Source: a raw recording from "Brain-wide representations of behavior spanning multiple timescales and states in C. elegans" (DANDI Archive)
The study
The authors record calcium in neurons across the head of freely crawling adult C. elegans while measuring locomotion and feeding with a separate camera. They ask how neurons represent behaviour, over which timescales, and how this depends on the animal's state.

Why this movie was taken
It is one recording of many, from the animals given one brief heat pulse halfway through about 16 min; it was not chosen for what it shows. Young adult, NeuroPAL strain SWF702; a stage tracks the head. Left: nuclear GCaMP (brighter when calcium rises) as recorded, turning with the head. Top right: the same, centred and rotated to hold the head roughly still. Bottom right: calcium-insensitive red nuclear markers, aligned alike; changes shared with this panel are motion or focus. The clip runs 0 to 59.54 s, 100 volumes 0.6 s apart; an infrared laser warms the worm by about 10 C for 1 s at about 16 s (gone within 3 s). Maximum projection over depth, lightly smoothed, fixed contrast, 0.36 µm pixels; possibly rotated or mirrored. Alignment is rigid, so bending remains; fast movement smears nuclei, overlapping nuclei merge, and neurons are not identified.

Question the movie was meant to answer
Do the head's movement and the GCaMP signal of its nuclei, judged against the red channel, change over the minute, and is any change related to the heat pulse?

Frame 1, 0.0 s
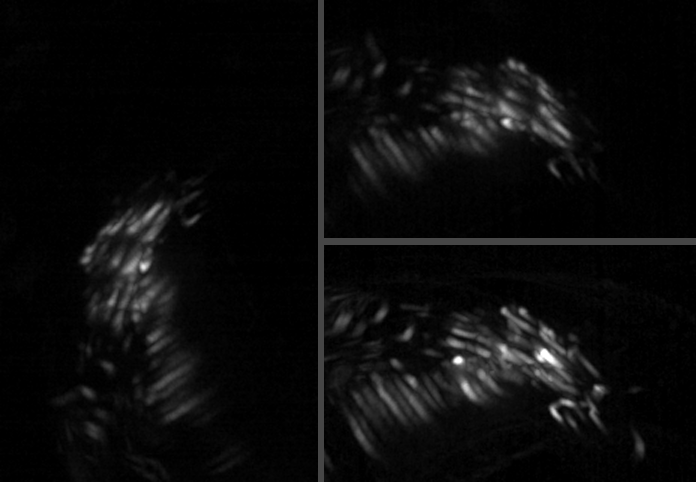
The head of this adult worm holds most of its neurons, packed into ganglia around the nerve ring, the neuropil where sensory neurons, interneurons and head motor neurons connect. The motor neurons drive muscles that bend the head, while command interneurons and their partners favour forward crawling or reversal. When a neuron depolarises, calcium enters and also rises in its nucleus, where GCaMP reports it; the red markers report only where nuclei are. In other work, thermosensory and nociceptive neurons, such as AFD, FLP and one AWC, respond to noxious warming (PMC5142811), which commonly triggers reversal. The pulse at about 16 s will test whether this worm's circuits and movement shift, and whether any shift outlasts the warmth.

Now, before the heat, the worm is already crawling backward according to the separate behaviour recording, so reversal circuits are engaged without the stimulus. The head is strongly bent, with the dense ganglia at the curve and the nose side turned toward the concave flank. The row of nuclei behind them on that flank probably belongs to the ventral ganglia and cord. Ganglion nuclei streak roughly lengthwise and the row's nuclei streak across the body in both channels, so the head is being drawn along while the neck sweeps sideways. One nucleus at the inner edge of the ganglia stands out in GCaMP but not in the red channel, suggesting higher calcium or stronger GCaMP expression; one frame cannot separate these.

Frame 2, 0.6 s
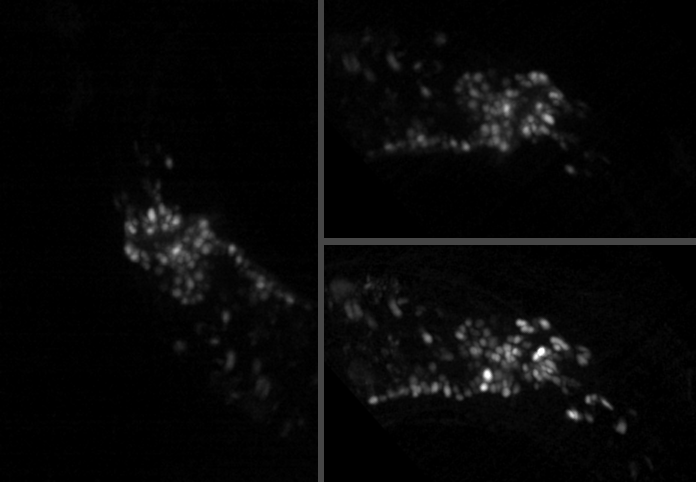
The worm's head has turned dorsally by about 50 degrees and nearly stopped by this volume: nuclei that were streaked are now mostly compact in both channels. The neck still curves toward the ventral flank, so the head has turned away from its own neck bend. A forward-crawling worm turns toward the inside of that bend; a head drawn backward along the body's track turns the other way, and the behaviour recording logs backward crawling here. Head and neck muscles contracting dorsally could add to the turn. The ventral row is now a thin file joining the ganglia, strengthening its reading as retrovesicular ganglion and anterior ventral cord. A nucleus-poor gap between the anterior nuclei and the larger group behind probably marks the nerve ring.

The nucleus that stood out in GCaMP cannot be matched confidently across this motion; its earlier prominence may partly reflect less smearing than its neighbours, so it is weak evidence for high calcium. The heat has not yet come, so this turn and this reversal are spontaneous.

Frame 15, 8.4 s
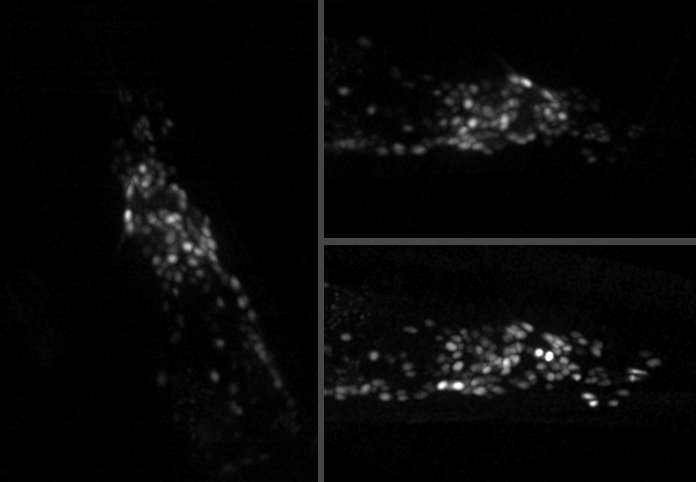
The worm ends a spontaneous reversal and crawls forward, all before any heat. The behaviour recording logs backing until 3.0 s and then forward crawling at about 0.1 mm/s or more. The head fits this: it turns a further 100 degrees or so dorsally by 2.4 s, against its ventral neck bend, then swings ventrally from 2.4 to 4.2 s, now with the bend. The neck curves the other way by 4.8 s, bends ventrally again near 7.5 s and lies nearly straight now. Dorsal and ventral head muscles probably contract alternately under head motor neuron drive.

One or a few cells at the dorsal edge of the ganglia, beside the nerve-ring gap, brighten in GCaMP from about 6 s to roughly twice their earlier level and are among the brightest now, with a thin process beside them. Red markers there show no matching rise, so calcium probably increased some seconds into forward crawling. RID, a dorsal-ganglion neuron that is quiet in reversals and rises with a lag during forward movement in other work (PMC5120884), is one candidate, but identity remains open. A cell just behind the gap is bright around 2 to 4 s and then eases, probably reflecting falling calcium after the reversal. This spontaneous variation is the baseline for judging the pulse.

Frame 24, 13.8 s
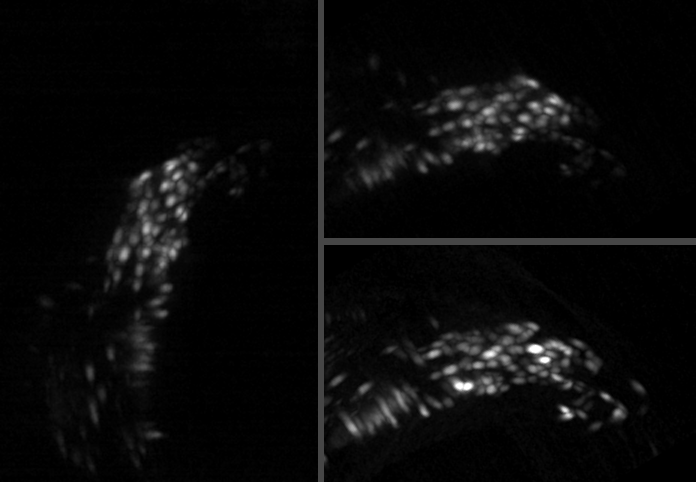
The worm briefly backs up and then makes a deep ventral bend, both spontaneously and before the heat. The behaviour recording logs a short reversal from 10.2 to 11.4 s; the head only swings modestly then. The neck curves afterward, the head turns ventrally by about 45 degrees between 12.0 and 13.2 s, and the nose tip is hooked ventrally by now. Nuclei of the ventral row behind the ganglia smear across the body in both channels, so the neck is sweeping sideways while the tracked ganglia move less. No reversal is logged during this bend, and the turn follows the neck's curve, so it probably steers forward crawling through joint contraction of ventral head and neck muscles.

The prominent dorsal-edge cells peak at 10.2 s and fall by about a third by 11.4 s, while red markers there hold steady; afterward they stay near that intermediate level. Calcium therefore probably fell as the worm backed up, before the ventral bend, which fits a cell favouring forward crawling better than one driven by dorsal bending. A few nuclei at the ventral edge beside the nerve-ring gap brighten from about 12 s as the ventral turn begins, without a red rise, perhaps ventral head motor neurons. One short reversal cannot establish either link.

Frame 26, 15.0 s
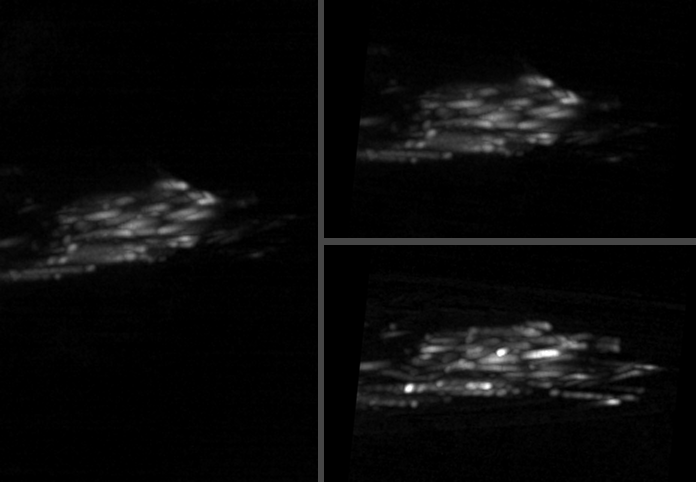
The worm now undoes its deep ventral bend, still before the heat. By 14.4 s the nose hook has opened and most nuclei are compact, so the head briefly slows while the neck stays curved. By 15.0 s the ventral row lies nearly in line with the ganglia, and the head has turned about 50 degrees ventrally from its heading at 13.8 s. The turn follows the ventral neck bend, and the behaviour recording shows net forward crawling with no reversal, so the bend is probably passing back along the body as the neck behind the head comes into line, with ventral muscles relaxing.

The nuclei are now drawn out along the body axis in both channels, with some still compact, so the head is moving lengthwise relative to the camera for part of the volume. That suggests a surge along the body's track, probably forward, though stage motion could produce part of it.

GCaMP remains prominent in the anterior dorsal-edge cells, and a thin process shows again beside them; their signal at 14.4 s is close to that before the deepest bend, so calcium has neither clearly recovered nor fallen. This quick straightening cannot be credited to the pulse.

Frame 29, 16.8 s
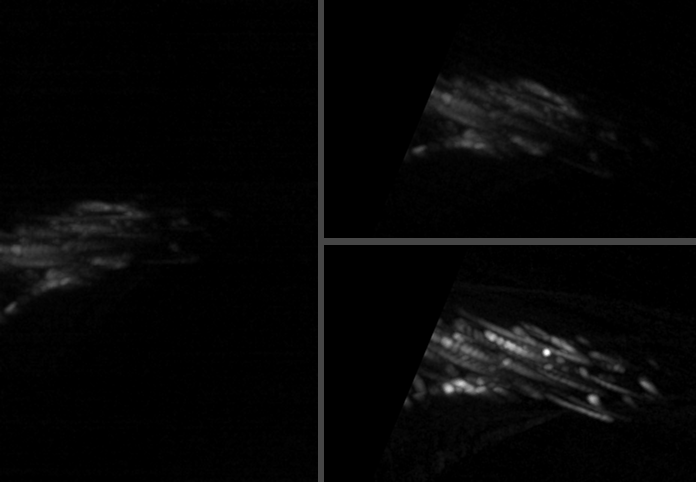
The worm abruptly pulls its head backward within about a second of the pulse, the start of a probably heat-evoked reversal that the behaviour recording also dates to 16.8 s. Nuclei in both channels are mostly compact at 15.6 and 16.2 s, so the earlier surge had subsided; by 16.8 s the ganglia have jumped tailward by about 30 µm and streak lengthwise, while the ventral row angles more steeply away behind them. Nociceptors such as FLP could drive backward command interneurons this quickly. In other work, forward-crawling worms given an infrared pulse to the head typically stop or back up and then turn (PMC5189946).

GCaMP dims across nearly all nuclei, by about a third relative to the red markers, which stay comparatively bright. Smearing alone is a poor explanation, because GCaMP stayed bright relative to red through the lengthwise streaking at 15.0 s. Two other worms given the same pulse lose about a quarter of their GCaMP signal relative to red at the same moment, including one already reversing. This broad loss is therefore probably mostly the sensor's response to warmth rather than neurons falling silent together, and it could mask calcium rises in heat-responsive cells.

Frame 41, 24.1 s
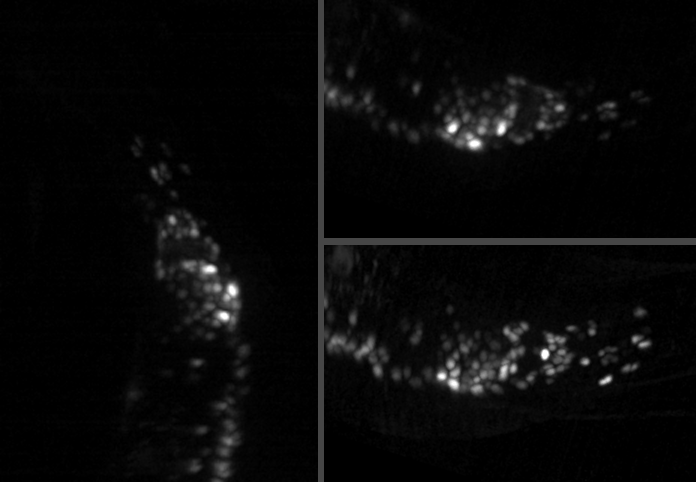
The worm is in a sustained reversal that outlasts the heat; the behaviour recording logs continuous backing from 16.8 s at about 0.1 mm/s. Its head swings about 200 degrees dorsally between 16.8 and 21.7 s while the neck first curves ventrally, then swings back ventrally by more than 100 degrees by 24.1 s as the neck curves dorsally. A worm crawling forward turns toward the inside of its neck bend; one backing along its track rotates the opposite way, as here. Feeding stops too: the recording counts nearly 2 pharyngeal pumps per second before the pulse and none from 18 s, so the arousal probably reaches beyond the locomotor circuit.

GCaMP across the ganglia has almost recovered relative to red by 17.4 s, supporting a transient thermal loss at 16.8 s. From about 19.8 s, roughly three nuclei, one near the nerve-ring gap and two farther back toward the ventral side, brighten and stay bright without a comparable red rise. Their calcium has probably risen, some 3 s after backing began, and outlasts the warmth. Reversal-promoting neurons such as AVA, AVE, RIM or AIB are plausible candidates, but identities are unknown. The earlier dorsal-edge cells fall to less than half their pre-pulse signal, so activity has shifted between cells rather than rising everywhere.

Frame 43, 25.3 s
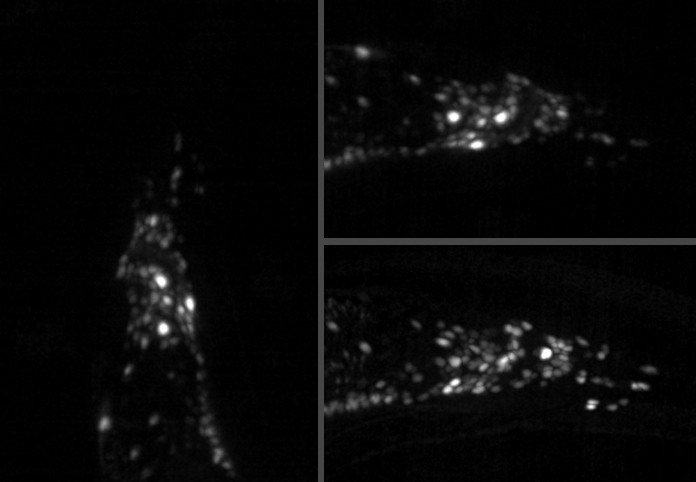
The worm switches its neck from a dorsal bend to a mild ventral one in about 1.2 s, so its undulation continues several seconds after the heat has gone. The ventral row passes through nearly straight at 24.7 s, then angles ventrally behind the ganglia, while the nose tilts ventrally. Ventral muscles are probably contracting as dorsal ones relax. Nuclei lengthen along the body in both channels at 24.7 s, and the behaviour recording still logs backing, so the reversal persists.

The three prominent GCaMP cells, one behind the nerve-ring gap and two farther back, stay bright throughout while the red markers show no matching brightness. Their calcium therefore does not simply follow bend direction, which fits activity tied to a longer-lasting motor state better than to alternating head-muscle drive. They remain only candidates for reversal neurons.

A cell on the dorsal flank well behind the ganglia now stands out in GCaMP, with little red signal and a thin process along the flank. A cell in the same place was faint at 16.2 and 19.2 s with the neck just as straight; it is now several times brighter, so its calcium has probably risen within about 9 s of the pulse, more slowly than the reversal began. Its identity is unknown.

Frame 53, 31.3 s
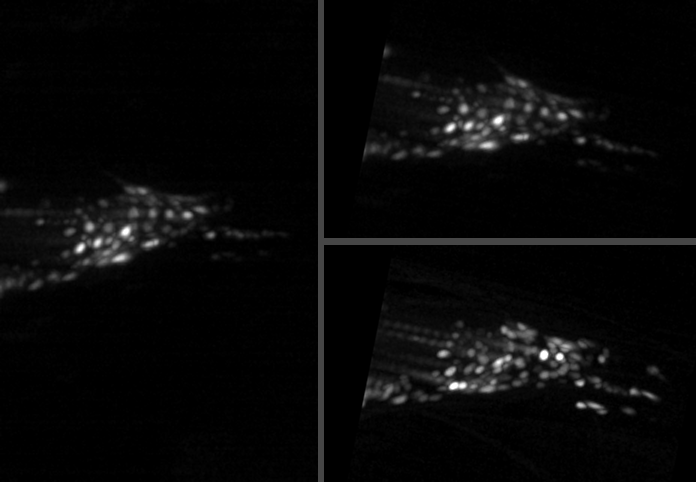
The worm ends its reversal and resumes forward crawling, and the activity that outlasted the heat declines with it. The neck passes from the mild ventral bend into a strong dorsal one by 28.3 s, then straightens by about 29.5 s. From 27.1 s the head swings roughly 110 degrees ventrally, at first against the dorsal neck bend. The behaviour recording logs backing until 28.3 s and forward crawling at about 0.1 mm/s by 30 to 33 s, so the later part of this swing is a ventral turn out of the reversal. Lengthwise streaks behind the ganglia in both channels fit axial motion.

The three cells bright since about 20 s stay prominent through 28.3 s, then fade gradually, the one behind the nerve-ring gap least; red nuclei stay bright, so calcium probably fell as the backward state ended. Meanwhile the dorsal-edge cells recover part of their signal, and nuclei at the ventral edge beside the gap more than double, without a red rise. Ventral turning neurons such as SMDV are candidates for the latter; SMD calcium peaks at reverse-to-forward transitions in other work (PMC7014571).

The dorsal-flank cell keeps showing while its GCaMP weakens, although overlap and the field edge make the latest values uncertain, so its rise is a slow transient that outlasts the reversal.

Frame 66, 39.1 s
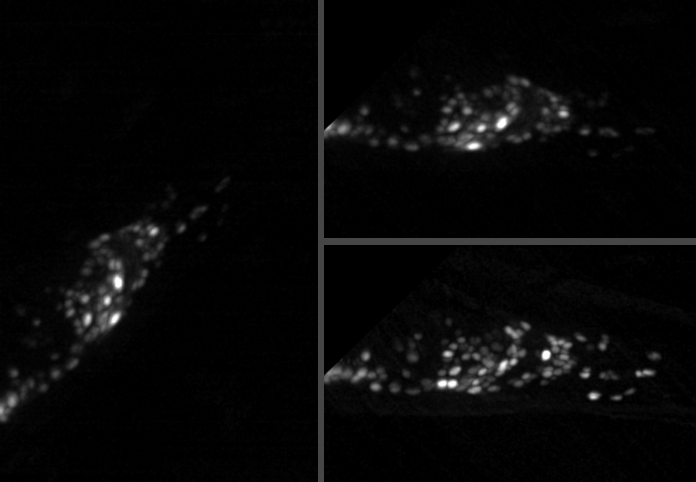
The worm slows after a stretch of forward crawling and then starts another long reversal. From 32.5 to 36.7 s its posture and heading change little, but the behaviour recording logs backing from 35.5 s, and the ganglia slip about 10 µm tailward between 34.9 and 36.7 s, so the bout begins gently before any turn. By 37.9 s the neck has bent sharply ventrally, with nuclei streaked in both channels, and by 39.1 s the head has swung roughly 90 degrees dorsally into line with the body behind. Turning opposite to the neck bend fits the head being drawn backward along the body's track.

The cells that faded after 28 s stay subdued through 36.7 s, then brighten, clearly by 38.5 s without a matching red rise, so their calcium has probably risen again, about 3 s into backing as in the heat-timed reversal. This recurrence strengthens their link to backward drive. The dorsal-edge cells, brighter during forward crawling, dim by 39.1 s and their process is no longer evident, hinting at opposing activity. The dorsal-flank cell that brightened after the pulse has faded substantially by 36.7 s and does not announce this bout. Coming about 20 s after the pulse, the reversal may be spontaneous or reflect lingering arousal.

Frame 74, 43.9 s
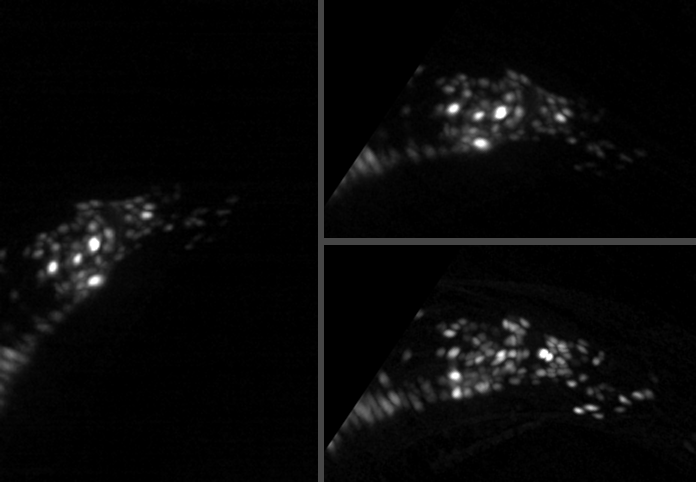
The worm is probably sustaining its second reversal, with body bends reaching the neck in quick alternation. The neck curves ventrally by 40.9 s, dorsally by 42.1 s and strongly ventrally again now, roughly one cycle in 3 s. Its head turns dorsally by about 40 degrees up to 42 s, then ventrally by about 60 degrees by 43.3 s. Each main turn again opposes the neck bend, as expected for a head drawn backward along the body's track. The ventral row now smears sideways while the ganglia stay compact, consistent with a bend arriving from behind, though tracking the head exaggerates this contrast.

Four GCaMP nuclei now stand out: one behind the nerve-ring gap, two farther back and one at the ventral edge. They strengthen by about 41 s and persist through both bend directions without a matching red rise. Their sustained calcium fits a shared backward-motor state, not alternating muscle drive. Identities remain unknown, and nearly 28 s after the pulse, heat need not be the cause.

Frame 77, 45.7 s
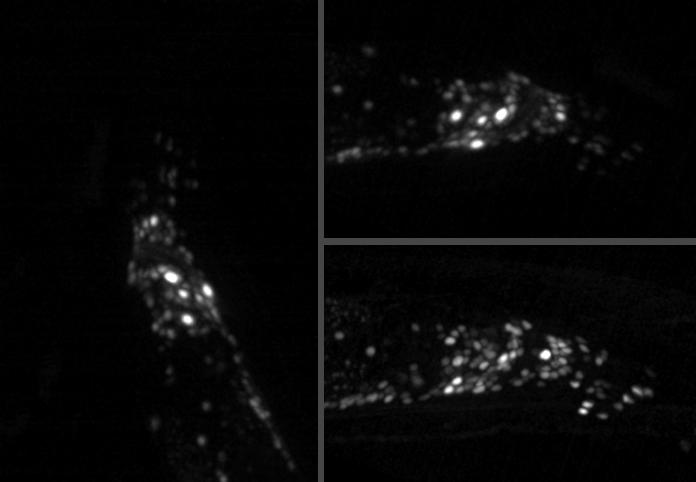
The worm is still backing up, as the behaviour recording confirms, while its ventral neck bend unwinds. The head turns about 80 degrees dorsally, fastest at first and slowing by 45.7 s, while the neck is still curved ventrally, so rotation again opposes the bend as in the earlier backing bouts. Relaxing ventral and contracting dorsal neck muscles could also contribute. The ventral row, smeared sideways at 43.9 s, now lies as a thin, nearly straight file of more compact nuclei, so its sideways sweep has slowed; the nose alone stays tilted ventrally.

The same four GCaMP nuclei stay bright throughout, with no matching change in the red markers. Calcium in these cells therefore remains high whether the neck is strongly bent or almost straight, which further supports activity tied to a sustained backward state. The dorsal-edge cells stay dim, at about half the signal they had during forward crawling at 32.5 to 35 s, although their red markers are unchanged, which supports an opposing state; a faint line along the dorsal edge may be their process or plain baseline GCaMP.

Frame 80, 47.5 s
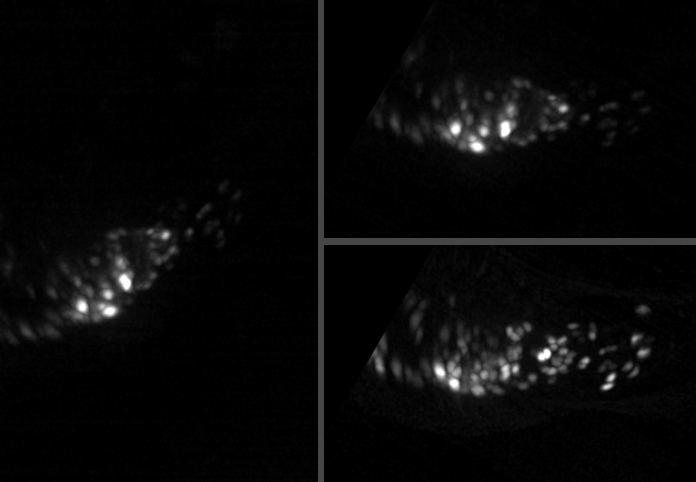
The worm is still backing up, because a new dorsal bend travels from behind toward the head. At 46.3 s only the far part of the ventral row curves dorsally; by 46.9 s the curve has reached just behind the ganglia, and by 47.5 s the row and rear ganglia smear sideways in both channels while the anterior nuclei stay compact. A wave moving headward along the body marks backward crawling, and this order cannot come from stage motion alone; the behaviour recording agrees. Dorsal body-wall muscles are probably contracting in sequence, driven in reversal by A-type motor neurons. The head barely turns at first, then swings roughly 80 degrees ventrally, opposing the neck bend as before, and the nose loses its ventral tilt.

The same four GCaMP nuclei remain prominent as the bend changes side, supporting sustained reversal-state calcium. Red nuclei at the rear ventral edge also look brighter, so small GCaMP changes there are uninterpretable.

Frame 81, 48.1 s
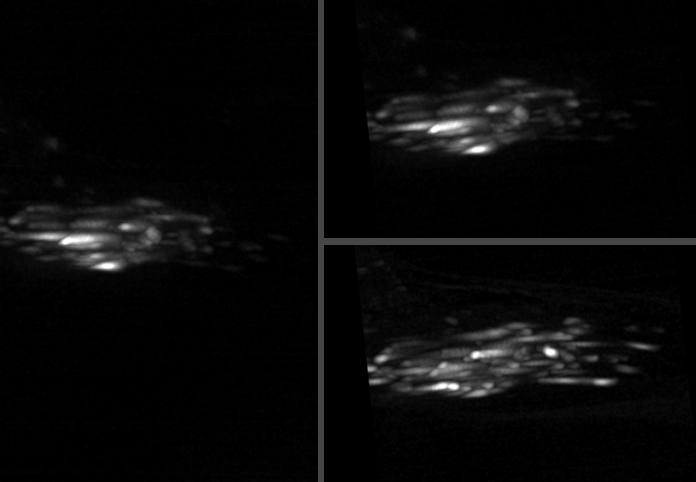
The worm is at the end of its long reversal, which the behaviour recording closes at this moment, and its head surges lengthwise. The head turns a further 35 degrees or so ventrally, and nuclei from the ganglia to the nose are drawn into streaks along the body in both channels. The ganglia have also shifted about 10 µm noseward in the camera view, opposite to the tailward jerk that opened the heat-timed reversal, so this is probably the switch from backward toward forward motion, although stage correction could contribute. A few nuclei beside the nerve-ring gap stay compact; since depths are scanned in turn, the surge was probably brief within this volume. Faint cells on the dorsal flank lie farther dorsal of the head's axis, suggesting the neck still curves dorsally. The ventral row has mostly left the field, so the body wave cannot be followed further.

At least two of the bright GCaMP cells, one at the ventral edge and one more central, remain prominent without matching red brightness, so reversal-associated calcium probably persists at the switch. The cell behind the nerve-ring gap cannot be matched confidently through the smear, so its apparent dimming is not evidence of a fall.

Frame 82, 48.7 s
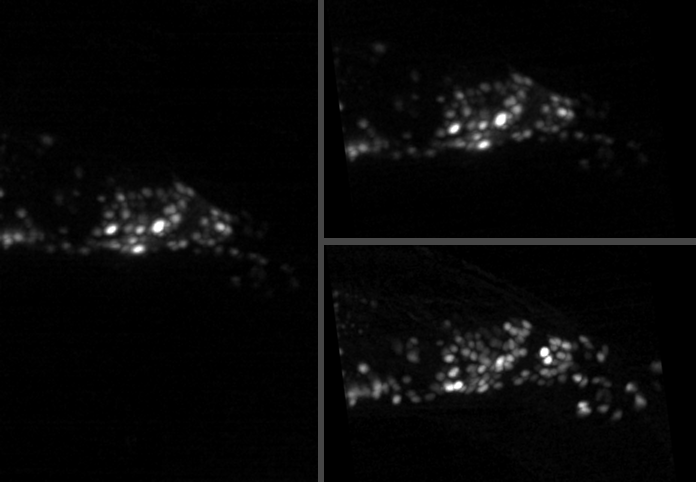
The worm has left its reversal, and its neck has nearly straightened, while the reversal-associated neurons stay bright for now. Nuclei are compact again in both channels, and the ventral row has returned to view almost in line with the ganglia, so the dorsal neck bend has largely unwound within about 0.6 s. The ganglia sit a further 10 µm or so noseward in the camera view, and the behaviour recording no longer logs backing, so the worm has probably begun crawling forward; stage recentring could add to the shift. The nose now tilts ventrally, suggesting that ventral head muscles are contracting relative to dorsal ones, either a head swing or the beginning of a ventral turn; one volume cannot decide.

Three GCaMP cells are unmistakable: one behind the nerve-ring gap, one farther back and one at the ventral edge, without matching prominence in red. The first cell's apparent dimming at 48.1 s was therefore probably smear. The fourth, also farther back, is now only modest, but a single volume after smearing is weak evidence that its calcium fell. Nuclear calcium signals thus outlive the backward movement itself, as expected if they decay over seconds.

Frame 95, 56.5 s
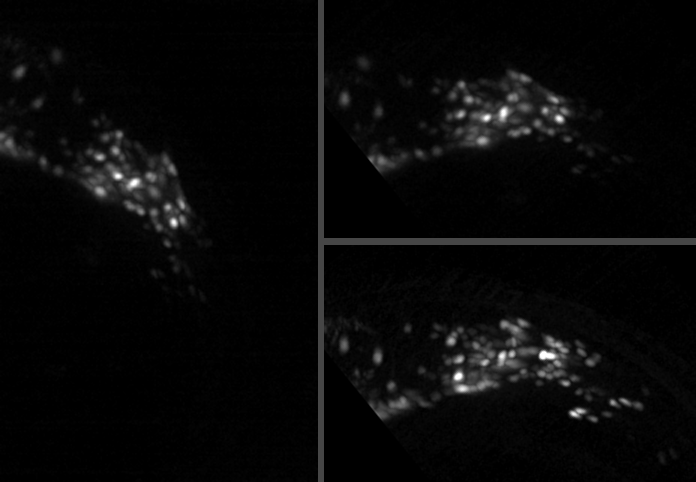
The worm leaves its long reversal through a ventral turn, crawls forward, then backs up again without a clear return of the reversal-associated group. Head and neck rotate ventrally together by roughly 120 degrees, fastest before 49.9 s and slowing by 52.9 s, following the mild ventral neck bend while the behaviour recording shows forward crawling. Post-reversal turns of this kind are common in other work (PMC7014571).

The bright GCaMP cells farther back and at the ventral edge fade by about 51 to 53 s, and the one behind the nerve-ring gap declines only slightly. Nuclei are compact and red markers hold their brightness, so calcium probably fell. During the turn, nuclei at the ventral edge beside the gap and the dorsal-edge cells both brighten, perhaps turning and forward-state neurons.

The recording then logs backing from 53.5 s, and the images agree: the ganglia shift tailward by about 8 µm, and the head turns back dorsally by nearly 90 degrees, faster after 55.3 s, as the neck bends ventrally. The dorsal-edge and gap-side ventral cells dim again by 55.9 s. One of the farther-back cells rises modestly, but the others do not, although speed is similar to the heat-timed bout. The group therefore marks long reversals more reliably than brief ones, perhaps because its rise lagged backing by about 3 s earlier.

